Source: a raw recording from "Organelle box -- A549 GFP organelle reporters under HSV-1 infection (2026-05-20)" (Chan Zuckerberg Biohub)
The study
Live A549 human lung adenocarcinoma cells, each well carrying one of eight GFP-tagged organelle markers, were left uninfected or infected with mCherry-tagged herpes simplex virus 1 at MOI 3 and imaged every 3 h on a spinning-disk confocal. The collection pairs organelle, label-free, nuclear and virus signals in the same fields.

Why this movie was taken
It is one field of the uninfected control (well D5, 9 fields) for the RAB11A marker; infected cells with this marker are in well C5 (16 fields). Top left: GFP-RAB11A (recycling endosomes), maximum projection that may not span the full cell depth. Top right: label-free phase reconstructed from brightfield, one plane. Bottom left: virus mCherry channel, one plane; no virus was added here. Bottom right: Hoechst (DNA), one plane. 0.349 µm per pixel. Eight frames at 0, 3, 6, 9, 12, 15, 18 and 21 h after virus was added to the infected wells. Contrast is fixed across this marker's movies; fluorescence is shown with gamma 0.7 and bright parts can saturate. Bleaching, drift and focus are uncorrected. Cells can move, divide or detach unseen between frames. The field was not chosen for what it shows.

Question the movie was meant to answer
Without virus, do the RAB11A signal, cell shape, cell number and nuclei change over 21 h, and if so how?

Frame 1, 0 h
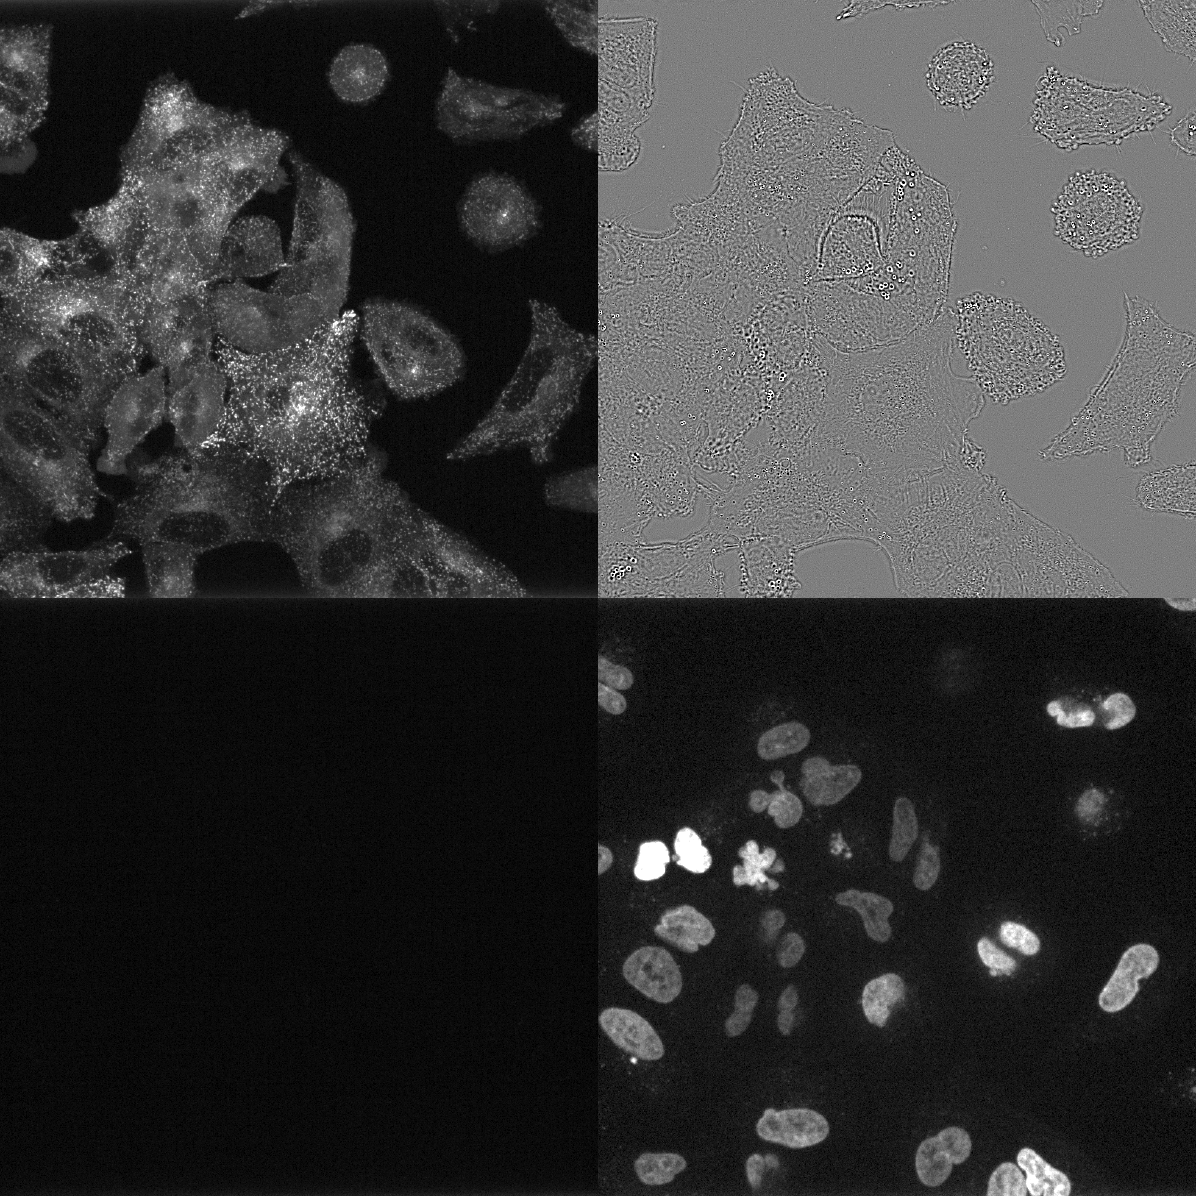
These are A549 lung epithelial cells, and the marker follows RAB11A, a small GTPase that cycles between cytosol and membrane. In its GTP-bound form it recruits motors and tethers that return internalised receptors and membrane to the cell surface, typically through a recycling compartment near the centrosome. In other work, HSV-1 has been reported to use endocytic and recycling membranes for envelopment, so these virus-free cells set the baseline for RAB11A, cell shape, cell number and nuclei. The empty mCherry channel fits the absence of virus.

At 0 h the recycling system looks organised: many cells carry scattered puncta, several with a denser juxtanuclear focus, including one rounded, isolated cell. Marker level differs greatly between neighbours. One cell in the island is packed with bright puncta, whereas others show mostly diffuse signal, probably cytosolic GFP-RAB11A. The cells form a flat, spread island beside loosely scattered cells, some rounded and granular, leaving open substrate for spreading.

The nuclei are already abnormal before any effect of time: several are lobed or budded, one is flower-like, and one spot holds small DNA fragments. An oval cell beside the island contains two nuclei, from recent division or failed cytokinesis. Earlier mitotic errors, stress or death could explain these shapes; virus cannot.

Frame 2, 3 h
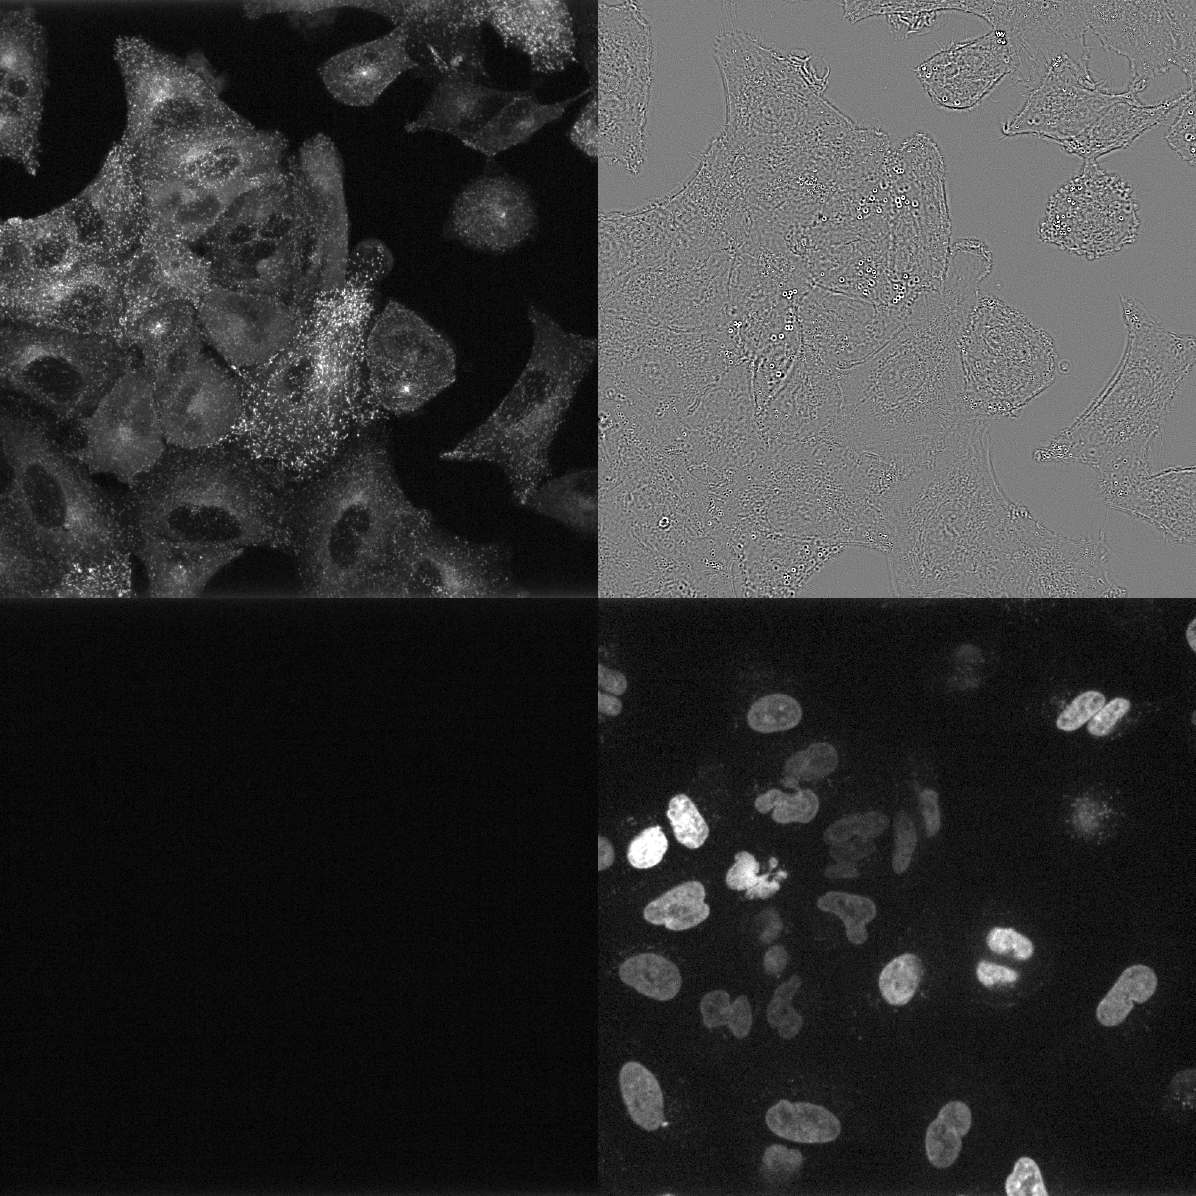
The cells are spreading and reorganising, consistent with recovery from recent division, replating or handling. Open substrate falls from about a third of the field to a quarter. The isolated round cell has flattened and become angular around its RAB11A focus, and the rounded cell inside the island has spread to close the gap beside it. The strongly punctate cell has elongated, its RAB11A carriers now partly lining up along its long axis, probably on microtubules.

The lobed nuclear pair near the upper right has become two smooth ovals, a real change of shape that spreading or recovery after mitosis could explain. Bright nuclei also look dimmer and more textured, but this need not be chromatin decondensation: Hoechst staining fell by about a quarter in the typical nucleus across the field, so bleaching or sharing of dye between nuclei would look the same. The flower-like nucleus remains lobed. The oval cell still shows two nuclei within one outline and one RAB11A focus, consistent with binucleation, though two closely joined cells are not excluded.

The DNA fragments noted earlier were probably not debris: a dim, multilobed nucleus now lies there, within the newly spread cell. A punctate cell has also entered at the top edge. The mCherry channel stays empty, so these changes are virus-independent.

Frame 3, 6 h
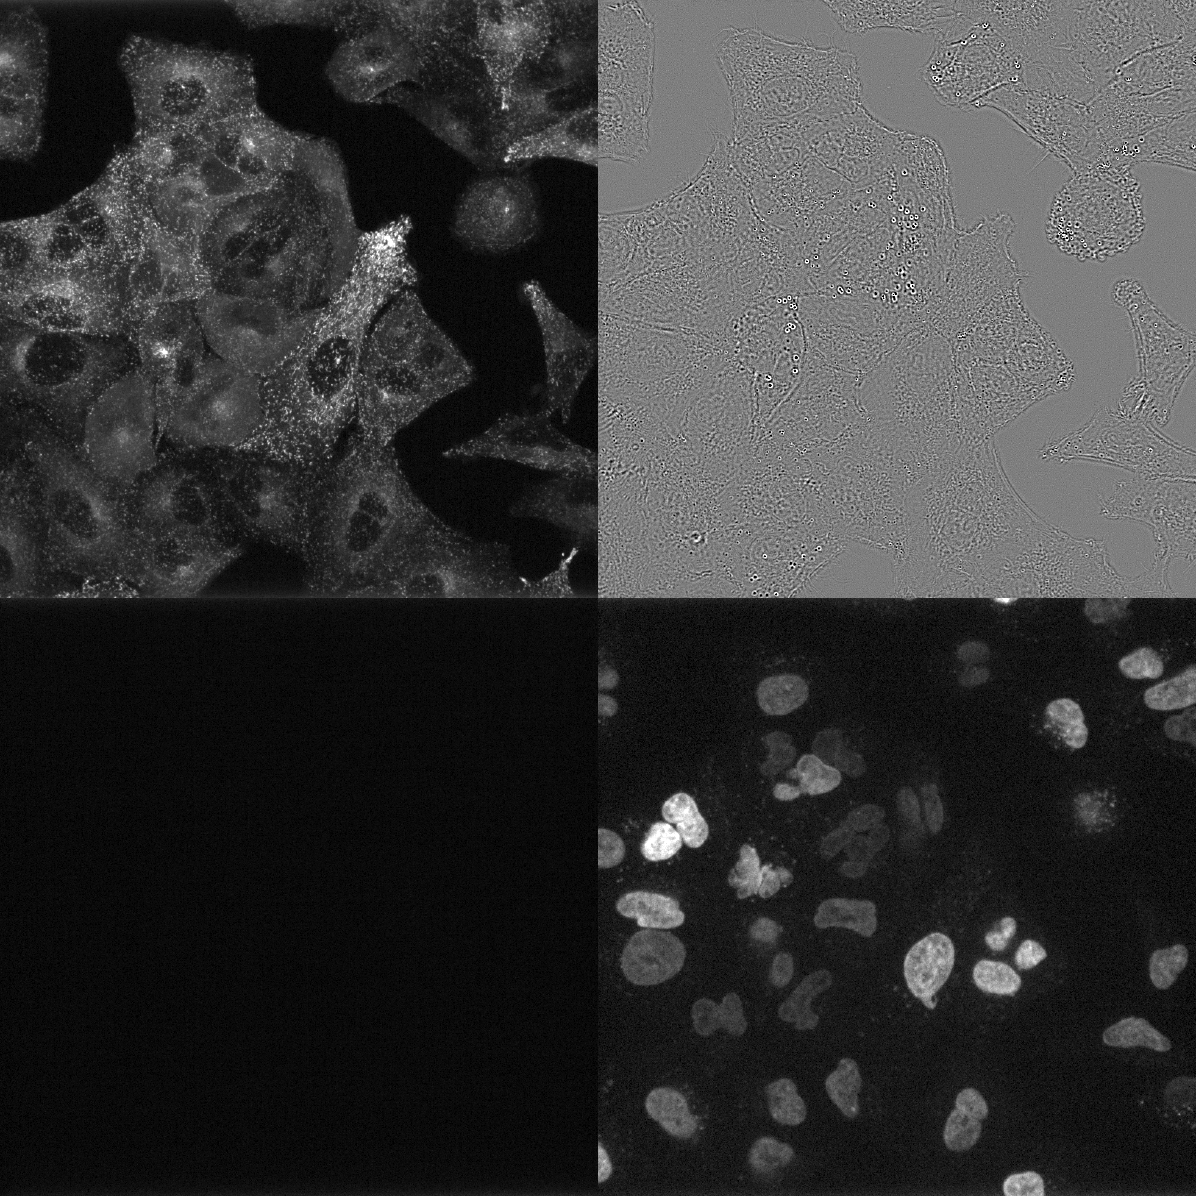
The uninfected cells are proliferating and migrating. Beneath the island, one large oval nucleus has been replaced by two smaller ones in adjacent cells. The lone spindle cell with a bilobed nucleus has likewise given way to two slender neighbours. Near the top of the island, one dim nucleus became two, each probably in a daughter cell that has rebuilt its own RAB11A focus. Mitosis itself went unseen, so immigration remains possible, but three such replacements favour division.

The strongly punctate cell has polarised toward open substrate, with RAB11A carriers concentrated at its advancing tip and its nucleus drawn to a small tail behind. In other migrating cells, RAB11 returns integrins to the surface; that may be happening here, although a thicker tip would also look brighter in projection.

The binucleate cell now shows three DNA bodies and has become more angular, its RAB11A focus weaker. Its upper nucleus probably separated into lobes, or their connection lies outside the plane. The mCherry channel remains empty.

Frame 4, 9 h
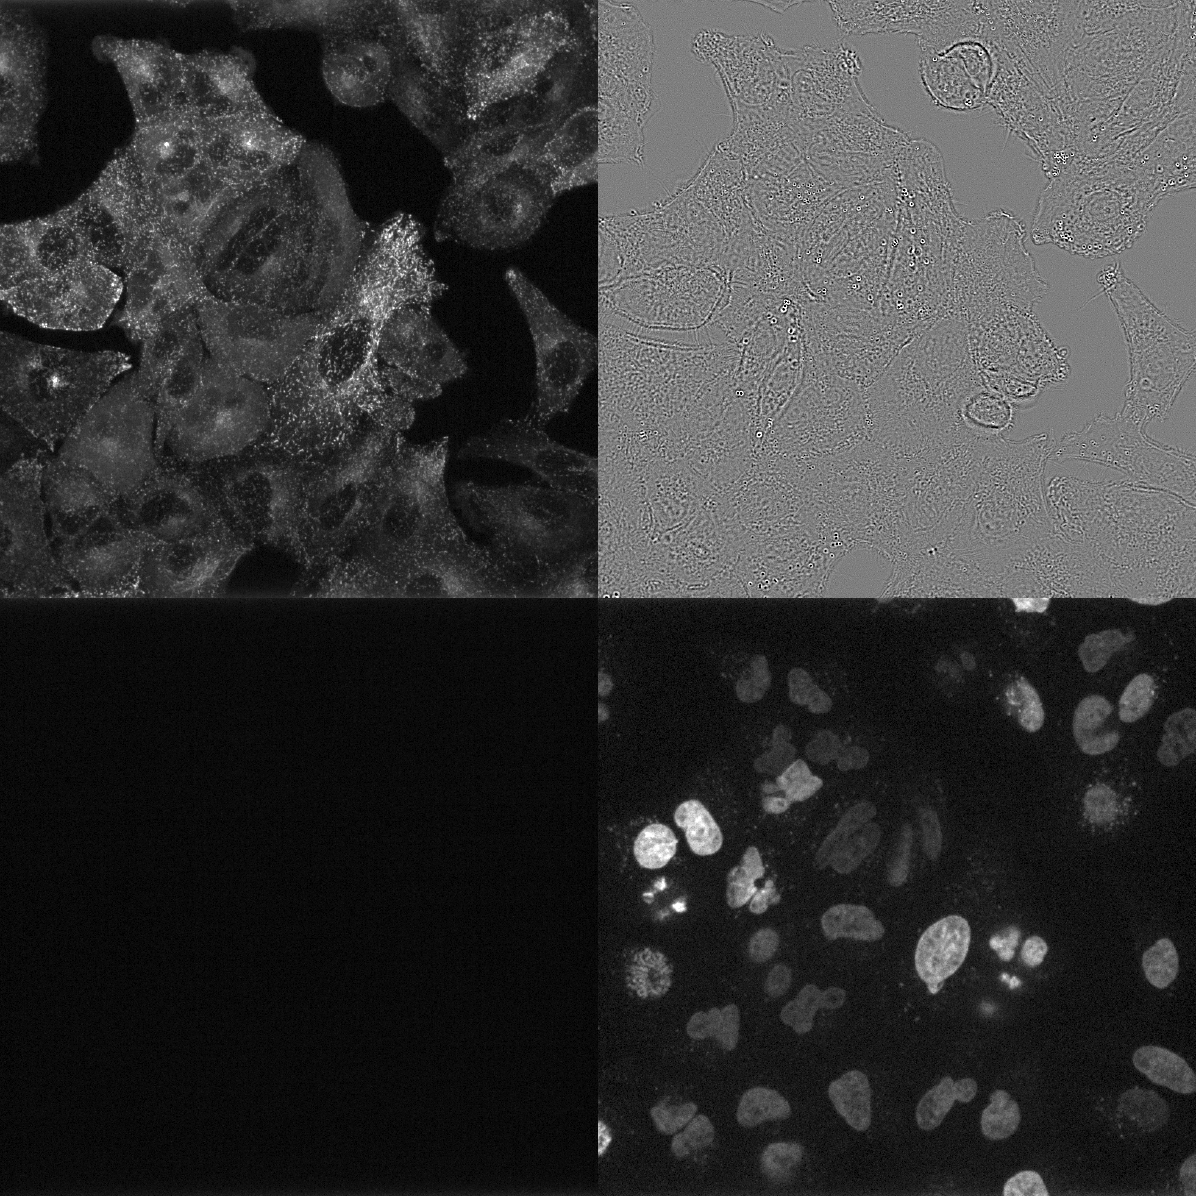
The uninfected cells are still proliferating, and mitosis is now visible directly. At the left of the island, a large round nucleus has condensed into a ring of chromosome threads, fitting prophase or prometaphase. Its cell keeps a bright RAB11A focus, probably recycling endosomes clustered at the centrosomes. The top island cell's single oval nucleus has become two, each with nearby RAB11A puncta, favouring completed division.

Just above the condensing nucleus, another nucleus has become several compact, bright clumps inside a rounded-up, oval cell still rich in RAB11A puncta. Multipolar mitosis fits, given so many lobed nuclei here, but apoptosis remains possible.

In the cell called binucleate, the lower nucleus has been replaced by two condensed masses coinciding with two small rounded bodies. Late division or apoptotic fragmentation could explain this, and the single-cell reading is now less secure.

The round cell beside the upper right cluster has spread, while the strongly punctate cell has broadened its RAB11A-rich front. The mCherry channel remains empty.

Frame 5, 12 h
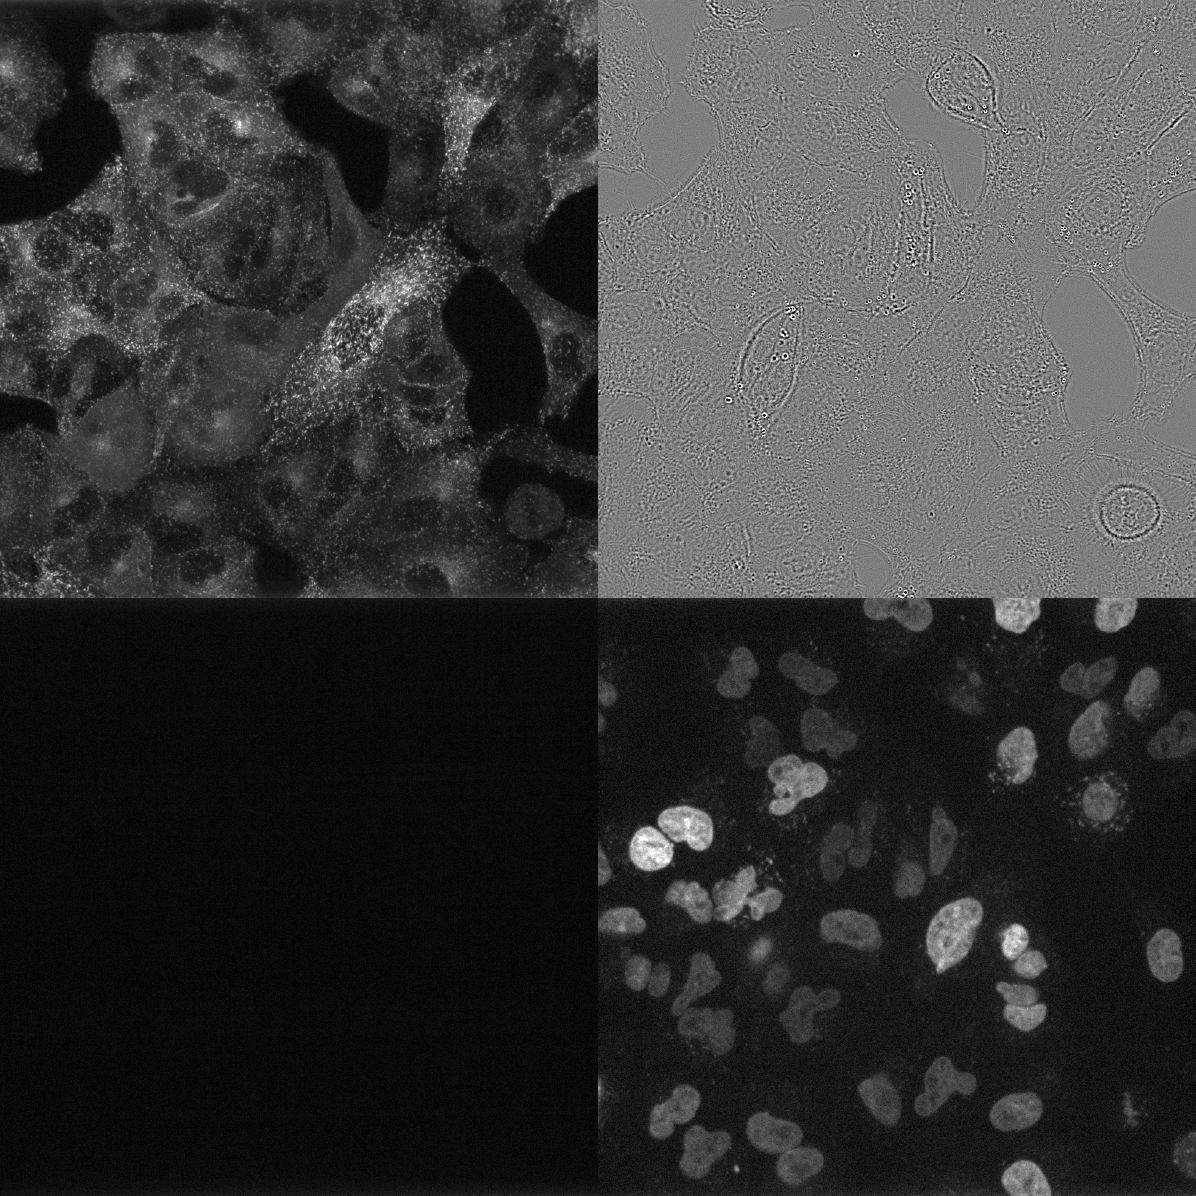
The uninfected cells are completing mitoses and spreading again, and another has entered division. At the lower right, a flat cell has rounded up. Its dim nucleus is now a narrow chromatin bar with small scattered pieces, fitting metaphase, perhaps with misaligned chromosomes. Its RAB11A signal is mostly diffuse, without a bright focus.

The 9 h apoptosis readings now look less likely. Beside the strongly punctate cell, the two condensed masses and rounded bodies have given way to two smooth nuclei in spread cytoplasm, next to the pair of nuclei that had not condensed at 9 h. This favours a completed two-way division of the lower nucleus, followed by chromatin decondensation, and makes four nuclei in all. Thin RAB11A-rich lines now run between them, most clearly between the old pair and the new one, probably along borders of separate cells. At the left, the clumped-chromatin cell has flattened and smooth or lobed nuclei occupy its neighbourhood. The condensing nucleus below it is gone, probably replaced by the small pair there, and its bright RAB11A focus has dispersed.

Advancing cells have joined the island to the upper right cluster, narrowing the open substrate to about a tenth of the field. The strongly punctate cell remains RAB11A-rich but now lies between neighbours. The mCherry channel stays empty.

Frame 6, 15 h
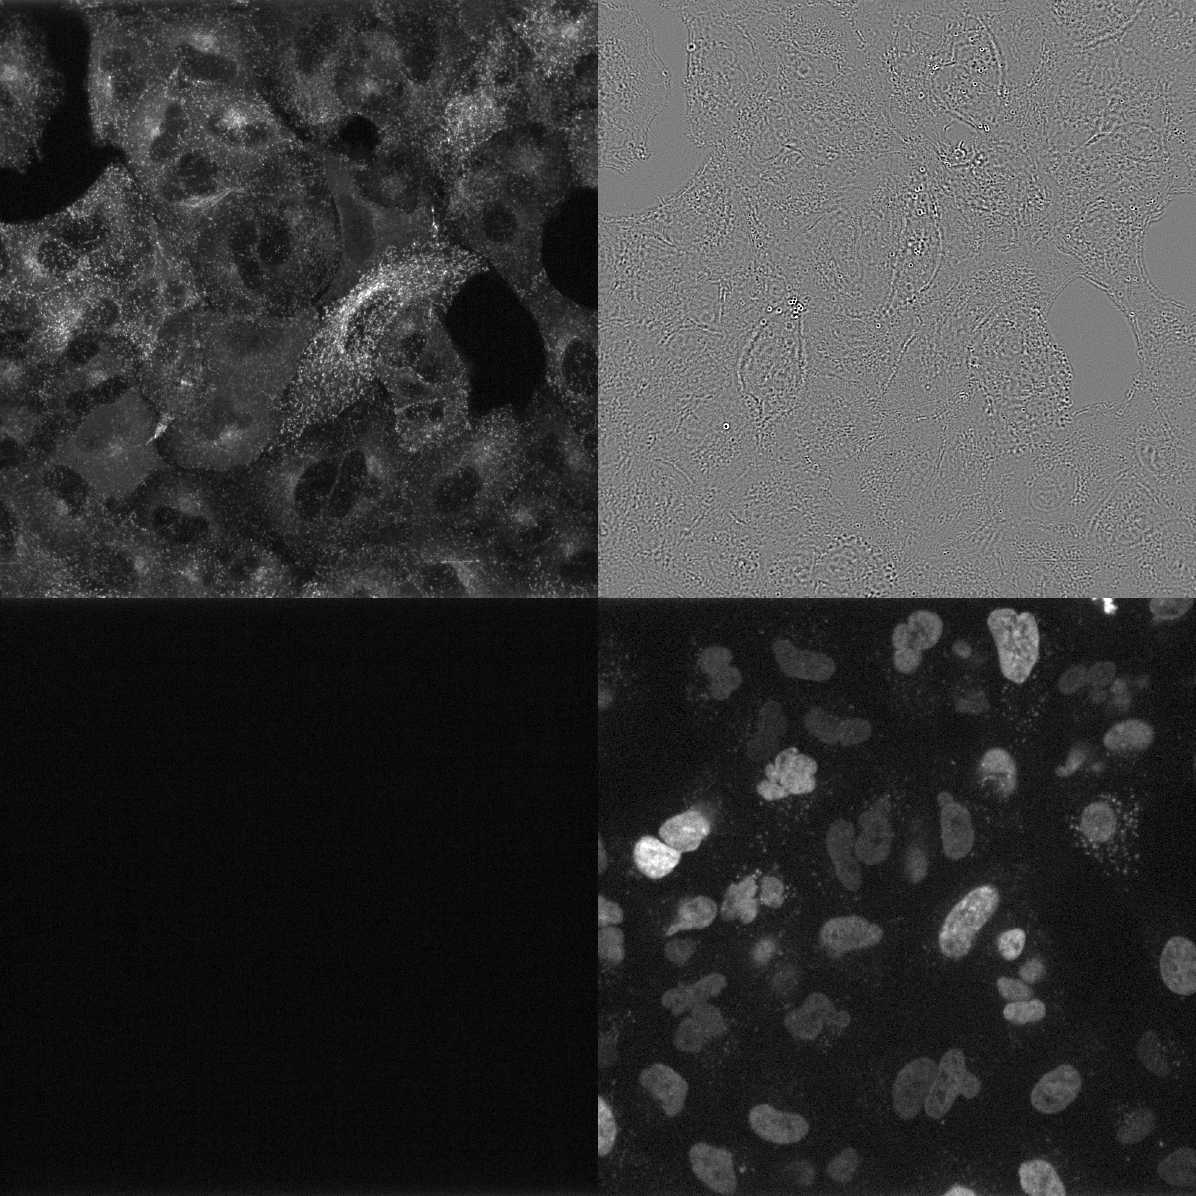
The uninfected cells are closing into a nearly continuous sheet as another division finishes. The rounded metaphase cell at the lower right has flattened, and two dim, smooth nuclei lie in its place, favouring chromosome separation despite the scattered chromatin. RAB11A puncta and a faint focus there fit recycling endosomes reassembling after mitosis. Spreading by this region and by the flat cells around the upper gap has filled most of the nearby open substrate, leaving about 6% of the field bare, in gaps at the right and left. The compact cell beside the upper gap still keeps a raised outline above its faint, out-of-plane DNA, so it has not joined in this flattening.

At the top edge, an intensely condensed, irregular chromatin mass has appeared; mitosis or death could explain it, since the cell is cut off.

The strongly punctate cell has bent around its neighbours, its nucleus elongating and RAB11A concentrating in a dense juxtanuclear band. Beside it, four small nuclei persist. A thin RAB11A-rich line still runs between the two lower nuclei, which fits daughters of one ordinary division now in separate cells. Whether the upper two nuclei share a cell remains open. The mCherry channel stays empty.

